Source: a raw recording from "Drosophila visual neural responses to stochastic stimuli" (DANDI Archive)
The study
The authors alter ion channel expression in single cell types of the motion-detection circuit in living Drosophila melanogaster, and ask how the timing of excitatory and inhibitory inputs relates to the speed tuning of motion detection. Mi1 is an excitatory medulla input to T4, a direction-selective cell type for light edges.

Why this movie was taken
It is one of many recordings made to measure responses to visual stimuli across cell types and manipulations; it was not chosen for its content and may be uneventful. This female fly overexpresses the potassium channel slowpoke in Mi1. Two-photon imaging (930 nm) of the optic lobe; one grey panel shows GCaMP6f in Mi1, brighter when calcium rises. The 195 frames cover 0 to 59.69 s, about 0.31 s apart, each averaging 4 raw frames, so faster changes are blurred. Times assume 13 Hz; the series header says 3 Hz, taken to be an error. Stimulus type and times in this clip are not stored; horizontal stripes or uniform flicker are probably stray stimulus light. Frames appear already motion-corrected, so jumps or black margins can occur. Contrast is fixed, with 1 px smoothing and 2x enlargement; scale and orientation are unknown, and no structures are labelled.

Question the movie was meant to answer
Does calcium signal in these Mi1 neurons change over the clip, and if so where and with what time course?

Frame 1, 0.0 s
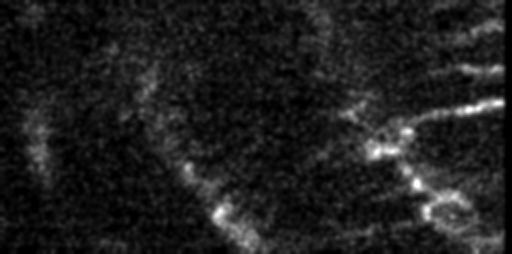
Mi1 neurons carry light-increment signals through the medulla, and this fly reports their calcium with GCaMP6f. From other work, each Mi1 serves one visual column: its cell body lies outside the neuropil, and its neurite arborizes near layers M1 and M5 and ends in M9/10, where it excites T4 dendrites with acetylcholine. Its input L1 releases glutamate and probably inhibits Mi1 through a chloride channel, so light, by silencing L1, lets Mi1 depolarize and calcium enter. Slowpoke is a calcium-activated potassium channel. Extra copies could hasten repolarization and reshape the timing of this excitatory input to T4, which is what the study tests.

Here the labelled Mi1 processes fall into three zones, probably successive arbor layers: beaded, partly ring-shaped branches that join thin neurites, a patchier oblique band, and a faint outlying patch. If so, the neurites lead toward the cell bodies and the faint patch is the M9/10 output, but the layers are unmarked. The rings could be branches encircling a column or cytoplasm around a dark nucleus.

Signal is strongest in varicosities and neurites and weak in the putative terminals. One frame cannot separate calcium from differences in expression, membrane density or focus, so this is only the baseline for comparison.

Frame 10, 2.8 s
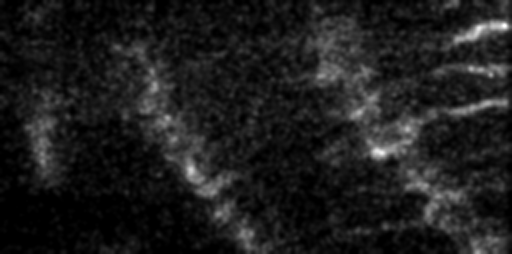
The Mi1 population dims briefly in every labelled layer, with a minimum at 1.2 s. The neurites and putative terminals rebound by 1.5 s, while the cup-shaped arbor recovers only by 2.2 to 2.5 s. Many cells repolarizing together would lower calcium in all layers, but the background between arbors also halves at 1.2 s and is back one frame later. A brief focus shift or loss of excitation light therefore explains the shared part better than a calcium cycle, which GCaMP6f would smooth.

A second change lasts longer: by 2.8 s, columns at one end of the two main arbor layers and the outermost neurite are brighter than at the start, while the beaded varicosities toward the other end are weaker. Mi1 columns are retinotopic, so this could reflect activity moving between neighbouring visual positions. Yet the ring loses its outline and branches change shape, which calcium alone would not cause. A tilt or depth shift of the brain is therefore more likely, and no clear Mi1 response can yet be isolated.

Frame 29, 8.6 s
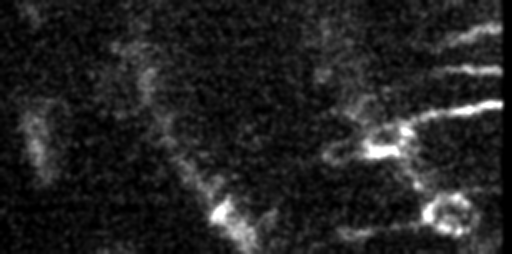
Two Mi1 groups change in turn. Horizontal stripes, probably stray stimulus light, appear at about 5.5 s, and by 6.2 s the first-layer varicosities beyond the cup, their counterparts in the middle of the second layer and the outermost neurite have dimmed and stay low. The cup and ring hold their signal, so excitation light was not simply lost. Calcium could have fallen in one set of columns, but a tilt at stimulus onset would also divide the field.

The cup's cell then brightens, its neurite from 8.0 s and the whole cell abruptly at 8.6 s. The signal climbs together in neurite, cup and the varicosities at the same end of the second layer, with little change in the low columns. Depolarization of one Mi1 cell would fill its neurite and both arbors in this way. The neighbouring ring rises too, so at least two cells probably take part.

The ring and cup keep their outlines through the jump, which argues for calcium, although a sharper side branch shows that focus helps. The putative terminals gain modestly, so a small change in output to T4 cannot be excluded.

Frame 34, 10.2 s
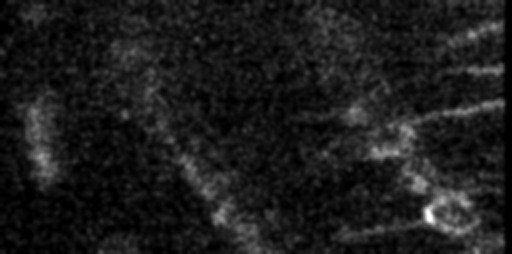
The calcium rise in this Mi1 subset does not last. The neurite and its cup-shaped arbor stay bright to 8.9 s, drop by 9.2 s, hold roughly level to 9.8 s and fall again by 10.2 s. The ring and the brightest varicosities of the next layer also weaken, which fits whole Mi1 cells repolarizing while pumps and exchangers clear calcium. GCaMP6f usually decays within several hundred milliseconds, so the stepped fall probably reflects calcium or tissue movement more than indicator lag. Extra slowpoke could aid repolarization, but without a control its effect cannot be read here.

The putative terminals hold or brighten slightly, so a uniform loss of excitation light is unlikely, and output to T4 need not have fallen. Depth still matters: the cup's side branch fades as a thin process and varicosity appear beside it, and one edge of the ring stays bright. The transient is therefore still only a candidate response.

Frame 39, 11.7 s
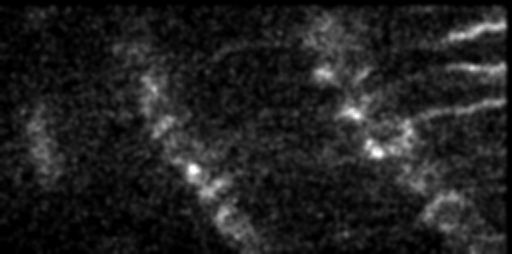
The Mi1 columns beyond the cup brighten after the stripes fade at about 10 s, reversing their fall at 6.2 s. Their first-layer varicosities rise unevenly from 10.5 s, and by 11.7 s these and the middle second-layer varicosities are nearly twice as bright as at 10.2 s. The build-up over more than a second at both arbor depths would fit depolarization admitting calcium in several neighbouring cells. Retinotopy would then explain why the rise is confined to one end of the array.

The ring and its process change the other way, dimming through 11.4 s. The cup dips and then breaks into a spot and a separate branch as it returns, a different fine process emerges between the layers at the opposite end, and a motion-correction margin appears at 11.4 s. The brain is therefore shifting as the stripes end, and tilt probably contributes to the exchange between ends.

The putative terminals fade from 10.2 to 11.4 s and only partly return, so they do not follow the brighter columns. Defocus could hide a response there, and output to T4 cannot be judged.

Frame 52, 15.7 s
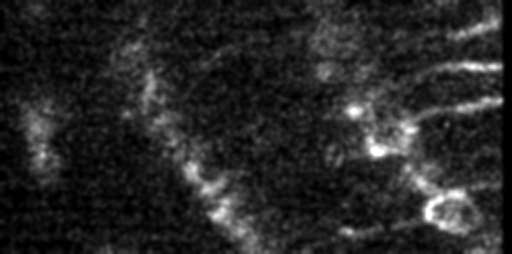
The Mi1 columns beyond the cup hold and extend their rise in the stripe-free interval. Their first- and second-layer varicosities brighten in both layers to a peak near 14.8 s and begin to fall by 15.7 s as stripes return. The margin has gone by 13.5 s while the signal stays high, so a brief sideways shift does not account for this plateau. Sustained depolarization of these cells would, though a lasting change in depth could still contribute.

The ring-shaped arbor brightens later, from 14.5 to 15.7 s. As its outline sharpens and closes, a neurite emerges on one side and a thin process ending in a varicosity on the other, toward the second layer, so much of this is the focal plane passing through more of that cell. The middle neurite lengthens into view as the outermost one weakens. These opposite connections make the ring probably a branch encircling a column rather than a soma, since fly neurons are typically unipolar.

A dip at 13.5 s, with blurring, reverses within a frame or two and looks like defocus. The putative terminals brighten with the ring near 15 s, which sharper focus could explain.

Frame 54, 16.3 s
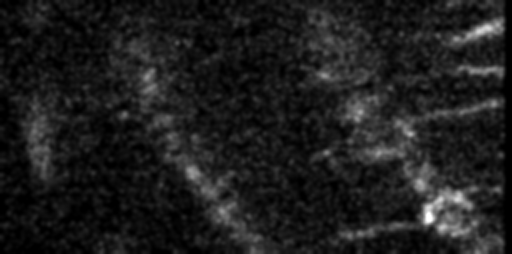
The Mi1 columns beyond the cup and the cup's cell dim within about 0.6 s as stripes return at 15.7 s, about 10 s after the first set. The cup loses about half its displayed signal by 16.3 s, leaving a short bar and a few spots. The second-layer varicosities fall almost as far and the putative terminals weaken too. Calcium would fall in this way if many Mi1 cells repolarized together, and the timing suggests the visual stimulus could be the trigger.

The ring is the exception. It loses little signal while its outline breaks into beads, and the outermost neurite hardly changes, so the excitation light did not simply fall. Either these columns respond differently or the focal plane favours them.

Movement clearly contributes: the middle neurite shortens and a fine process appears beside the cup. The best hint of falling calcium is the cup's neurite, which dims while staying traceable along the same path, but a slight depth shift could do the same. A repeat of both the stripes and the same split between columns would favour a stimulus-locked cause, whether neural or mechanical.

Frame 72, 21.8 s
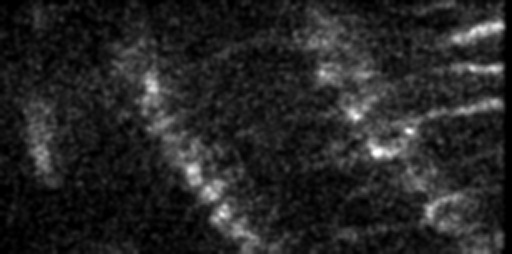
The Mi1 array passes through a second low phase and a second rise. From 16.6 to 19.7 s, with stripes present, the columns beyond the cup stay dim in both layers. As the stripes end near 20 s they climb over about 2 s, and by 21.8 s their varicosities are roughly twice as bright. This repeats the change after 10 s and makes a stimulus-locked rise in their calcium more likely.

The cup's cell follows a different course. It is at its lowest at 16.6 s, then neurite, cup and the nearest second-layer varicosities brighten together at 18.2 s, still during stripes, weaken and rise again from 20.0 s. Their shared timing fits one Mi1 cell depolarizing, although the cup is redrawn from a bar to a loop and then to two bright varicosities.

The ring dims and its process fades as the far columns brighten, and the correction margin reappears at 20.9 s. Brain movement thus coincides with the switch again, and opposed calcium changes cannot be separated from tilt. The putative terminals fluctuate without a lasting gain, so no change in output to T4 is evident.

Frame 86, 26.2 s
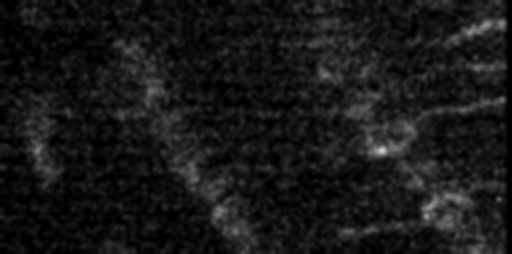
The Mi1 columns beyond the cup hold high signal from 21.8 to 25.5 s, then fall together when stripes return. The cup shares the plateau, apart from a dip at 24.6 s. By 25.8 s the far columns have dropped, and by 26.2 s the second-layer varicosities, cup and all three neurites are dim, as falling calcium in many repolarizing cells would produce. This is the third such fall, each within about a second of stripe onset and about 10 s apart, so a repeating stimulus probably drives it.

The correction margin is absent during the plateau, so the high signal does not depend on the sideways shift seen at its start. Depth still changes: the cup closes into a loop as it dims, although its neurite fades along an unchanged path. The ring loses less than the far columns, which a tilt or a different visual position would explain. The putative terminals also dim by about a quarter or more, with the rest of the population, so a fall in their calcium or focus is possible.

At 22.5 s the cup joins its neurite through a varicosity, supporting one Mi1 cell. Cup and ring are probably similar column-encircling arbors cut at different depths.

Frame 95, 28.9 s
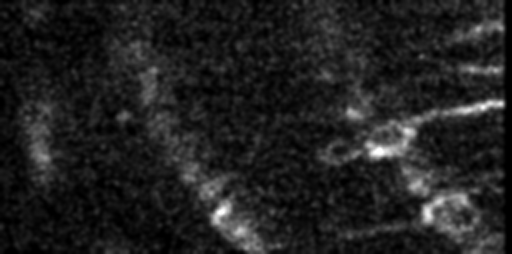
The cup's Mi1 cell regains signal over about 2 s while stripes persist, making this a strong candidate for calcium entry in one cell. Its neurite brightens along an unchanged path by 27.4 s and is brightest at 28.3 and 28.9 s; the cup and the nearest second-layer varicosities rise with it after a short dip at 28.0 s. Neurite and both arbor depths rising together would follow from depolarization of the whole cell. The ring also brightens from its 26.5 s low.

The columns beyond the cup stay dim in both layers and do not take part. The recovery is therefore not a general return of excitation light, and neighbouring visual positions seem to behave differently during the stripes. The cup's rise comes about 3 s after stripe onset, similar to its rises at 8.6 and 18.2 s, so a stimulus reaching this column late in the period is possible.

The focal plane still shifts. A small loop joins the cup on the side toward the second layer by 28.3 s, probably a side branch coming into view. The putative terminals regain a little from their low at 26.2 s without a clear separate response.

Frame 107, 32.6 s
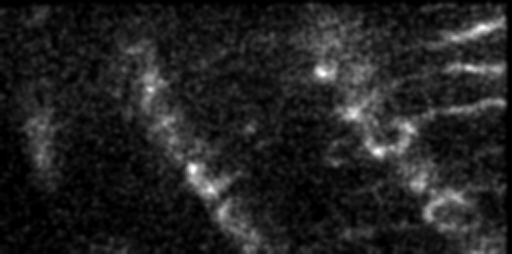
The cup's rise proves brief, and the columns beyond it then brighten as the stripes end. By 29.5 s the cup, its neurite and the second-layer varicosities at that end have dropped, the neurite along an unchanged path, as calcium clearing from one Mi1 cell would produce. The ring barely dims at first, which argues against lost excitation light, though the cup also loses its upper edge and side loop.

From 30.5 s the first-layer varicosities beyond the cup, many second-layer columns and the outer neurites climb, reaching about twice their earlier level by 32 s. This is the third such rise after stripes fade, about 10 s after the last. Its recurrence favours a stimulus-locked change in these cells over random drift. The rise is well under way before the correction margin appears at 32.0 s, but the ring and its process fade through 31.4 s and the cup reopens into a U, so depth also changes.

At 32.6 s the farthest clear first-layer varicosity jumps above its risen level, a possible local calcium event resting on one frame. The putative terminals show no sustained gain.

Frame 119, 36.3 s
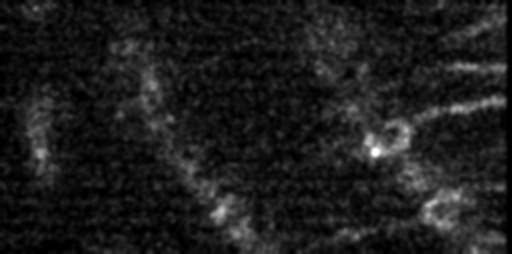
The Mi1 columns beyond the cup stay high until 35.7 s, then fall by 36.3 s as stripes return. Their first- and second-layer varicosities lose about half their displayed signal within two frames, and the outermost neurite dims, as falling calcium across many repolarizing cells would produce. Stripes and falls have now come together near 6, 16, 26 and 36 s, so the 10 s rhythm most likely follows a repeating stimulus.

The ring instead brightens sharply at 36.0 s, its process toward the second layer gains contrast and the cup closes into a loop. Uniform loss of excitation light cannot explain this split. A tilt provoked by the stimulus or different responses at different visual positions could. The putative terminals brighten with the ring at 36.0 s and then settle back, so they do not follow the falling columns.

Before that, the cup's cell is the best separate candidate. Its basal varicosity brightens by 33.8 s, and its neurite rises unevenly from 34.2 to a peak at 35.1 s. The extra jump at 32.6 s has gone by 33.2 s and was not sustained, although that varicosity keeps its raised plateau.

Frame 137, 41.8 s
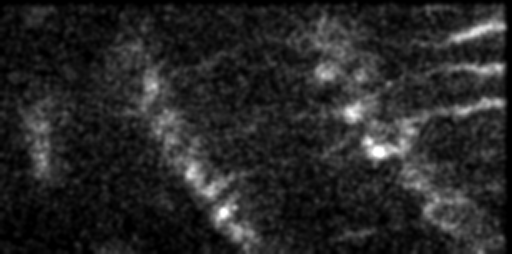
Two Mi1 groups recover one after the other. While stripes persist, the columns beyond the cup stay low, and the cup's cell reaches a deep minimum at 38.5 to 38.8 s. Between 39.1 and 39.7 s its neurite, cup and the nearest second-layer varicosities brighten together, with the ring. Shared timing across one cell's neurite and both arbors fits depolarization and calcium entry. By 40.9 s the cup and neurite have fallen, the neurite along an unchanged path while the outermost neurite stays bright, so lost excitation light does not explain the decay.

The stripes fade near 40 s and the columns beyond the cup then climb, about doubling by 41.2 to 41.8 s in both layers along with the outer neurites. This is the fourth such rise. If stripes mark a brighter screen, falling during them is the reverse of the usual Mi1 ON response; if they mark patterned or flickering light, the sign cannot be inferred.

The ring and its process fade as this happens and the correction margin returns at 41.5 s, so tilt probably contributes. A fine process runs from the middle neurite toward the varicosity beyond the cup, probably a neighbouring Mi1 cell. The putative terminals gain little that lasts.

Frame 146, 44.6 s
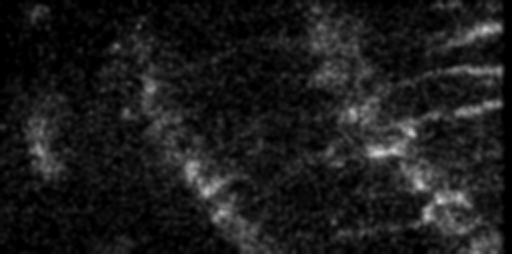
The Mi1 columns beyond the cup stay high through this stripe-free interval, as in earlier cycles, easing only at its end. The cup's cell peaks within it and then declines. At 43.1 s the cup's basal and upper varicosities, its neurite and the ring are bright together, which could be shared depolarization. The ring's process toward the second layer also returns then, so sharper focus at that end contributes, but the far columns keep most of their signal and the earlier tilt has not simply reversed.

The cup falls in steps through 44.6 s, its solid base shrinking to a bar. Its neurite is still bright at 43.7 s and then dims along nearly the same path, as clearing calcium could produce. Over the same period a varicosity sharpens between cup and ring and the middle neurite lengthens into view. The correction margin, present since 41.5 s, is gone by 44.0 s, so the brain is moving back while the far columns remain bright.

The late fall also reaches the second layer, but the putative terminals weaken little. Output to T4 shows no matching change.

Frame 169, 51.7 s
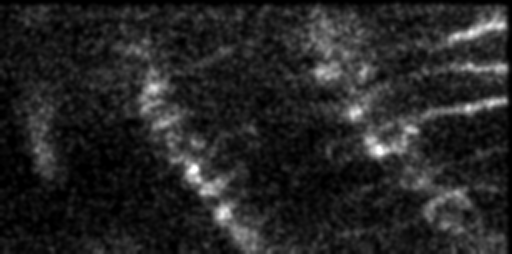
The Mi1 groups again separate by stripe period. After a brief shared dip at 44.9 s, stripes return near 45.5 s, and from 46.5 to 50.5 s the columns beyond the cup stay low in both layers. This fourth interval of about 10 s strengthens the link to a repeating stimulus.

Within that low phase the cup's cell brightens between 47.1 and 48.0 s. The cup, its neurite and the nearest second-layer varicosities roughly double with their main outlines kept, and the ring rises with them, as depolarization of at least two cells would produce. The far columns and middle neurite gain little, so excitation light did not simply increase. The ring's process emerges and the putative terminals gain about a quarter, so sharper focus or some output calcium may contribute. The cup weakens by 49.2 s while its neurite stays fairly bright.

The whole population is dim by 50.5 s and the ring blurs into a patch, so defocus explains much of that drop. As the stripes end, far columns and cup rebound sharply by 51.1 s and stay bright to 51.7 s, while the ring recovers only partly. The correction margin marks movement at this switch too.

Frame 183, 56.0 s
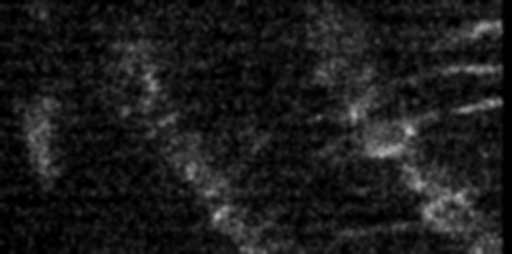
The Mi1 population holds a fairly high signal for more than 3 s without stripes, then drops abruptly between 55.4 and 56.0 s. At 52.3 s the cup, all three neurites and several second-layer varicosities brighten together, a candidate for shared depolarization, but the ring also sharpens, so better focus contributes. A partial dip at 53.5 s soon reverses, last in the middle neurite.

The final drop follows the return of stripes at 55.7 s, as at 26.2 and 36.3 s. It is deepest in the columns beyond the cup, which lose about half their displayed signal in both layers, and strong in the cup, its neurite and the nearer second layer. Calcium clearing from many repolarizing cells would do this. The ring keeps much of its signal, its process toward the second layer persists and the putative terminals change little, so the loss is not uniform.

That split could reflect columns at different visual positions, or a depth shift at stimulus onset; the cup's change into a hazy, closed loop shows that some shift occurs. The dimming is thus tied to the stripes, but its share of calcium and movement cannot be separated here.

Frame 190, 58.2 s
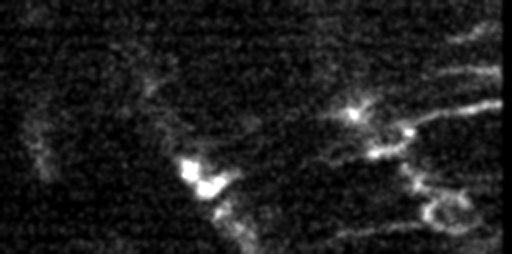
A single Mi1 cell beyond the cup gives the strongest candidate calcium rise so far. Its second-layer pair of varicosities shows a V-shaped outline by 57.2 s, gains modestly by 57.8 s and saturates the display by 58.2 s. The first-layer varicosity beyond the cup rises in step, about doubling from 57.5 to 58.2 s. The two arbors have also tended to vary together before this, and a fine process between them brightens now, so they probably belong to one cell. Depolarization of that cell would admit calcium at both depths.

Neighbouring columns do not follow: the adjoining second-layer varicosities, the ring and the cup's neurite change little and the cup gains only about a fifth. Lost or added excitation light therefore cannot explain the jump. Sharper processes and weaker opposite-end columns show that focus shifted too, and the peak still rests on one frame.

The jump comes about 2.5 s into the stripe period, while the other far columns stay low as in earlier cycles. A stimulus link is possible, but this cell made no such jump in those cycles. The putative terminals fade, so output to T4 remains unread.

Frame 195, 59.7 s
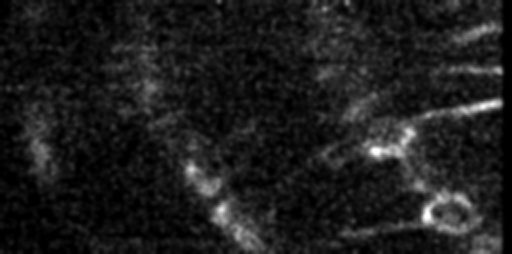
The bright Mi1 cell beyond the cup completes a transient, which strengthens the case for calcium entry. Its paired second-layer varicosities still saturate the display at 58.5 s, as its first-layer varicosity peaks, so the jump no longer rests on one frame. Both arbors then decline from 58.8 s. By 59.7 s the first-layer arbor is back at its earlier level and the second-layer pair is close to its neighbours, though still somewhat above where it began. Matching decay at two depths over about a second fits one cell repolarizing, with pumps and exchangers clearing the ion and GCaMP6f adding some lag.

All the cells except the ring dim at 59.1 s, probably through movement. At 59.4 s the cup, neurites and adjoining column recover, and the active cell rebounds only slightly and unevenly. At 59.7 s the cup and its neurite keep rising while the active cell falls, so lost excitation light cannot explain the decay. The side branch fading as well suggests some defocus.

The cup's cell shows only a small rise and no matching decay. The putative terminals show no matching transient. Without logged stimulus content or a control, neither light nor slowpoke can be credited.

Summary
Mi1 neurons relay light increments through the medulla to T4. From other work, light silences glutamatergic L1, which relieves inhibition of Mi1, with GABA also shaping the response [PMC6845231]; Mi1 depolarizes, calcium enters, and acetylcholine is released onto T4 dendrites. Overexpressed slowpoke, a calcium-activated potassium channel, could change repolarization and so the timing of this input.

Over the minute, GCaMP6f signal followed a cycle of about 10 s. Stripes, probably stray stimulus light, lasted about 5 s from near 5.5, 15.7, 25.5, 36, 45.5 and 55.7 s. Columns beyond the cup were low in both arbor layers during stripes and about 1.7 to 2.4 times brighter between them, falling within about a second of stripe onset and rising over about two seconds. The ring was slightly lower between stripes and the putative terminals barely changed. Within stripe periods, single cells brightened for a second or two: the cup's cell at 8.6, 18.2, 28.3 to 28.9, 39.7 and 48.0 s, sometimes with the ring, and a cell beyond it at 58.2 s. The brain also moved as stripes ended, so focus contributes throughout.

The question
Yes for fluorescence, probably for calcium. The rhythmic change is confined to columns beyond the cup and the outer neurites, with weaker change in the cup. It persists after the correction margin disappears and arbor patterns are largely kept, which favours calcium, but a stimulus-locked depth shift cannot be excluded. The clearest transient is one cell beyond the cup: its first-layer varicosity and second-layer pair rise by 58.2 s, peak to 58.5 s and decay by 59.7 s while the cup changes little. The cup's neurite, cup and nearest second-layer varicosities rise together in the same way, most clearly at 8.6, 39.7 and 48.0 s. No sustained trend appears. Without stimulus content or a control fly, neither light increments nor slowpoke can be credited.

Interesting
First, the far columns dim during stripes, although Mi1 calcium normally rises when light comes on. Stripes may mark moving or flickering light rather than a brighter screen, or surround inhibition may suppress these columns. Another recording of a slowpoke fly, with a very similar view, also dims in its main columns during stripes, so the effect is repeatable; whether it is neural is less sure. Confidence is moderate for the stripe link and low for its cause. Logged stimuli, blank trials and a calcium-insensitive red marker would separate response from movement.

Second, transients join arbors at two depths and fall about 2.5 to 4 s after stripe onset. Each may be one Mi1 cell depolarizing as a feature crosses its visual position. Confidence is moderate for whole-cell events and low for the trigger, since the 58.2 s cell jumped in only one cycle. Sparse labelling and a single moving edge would test it.

Third, the putative terminals barely followed the brighter arbors. They may belong to other columns or lie out of focus, which I think likelier than weak coupling to the output layer. Tracing single cells and imaging terminal calcium or acetylcholine release, with and without extra slowpoke, would decide.

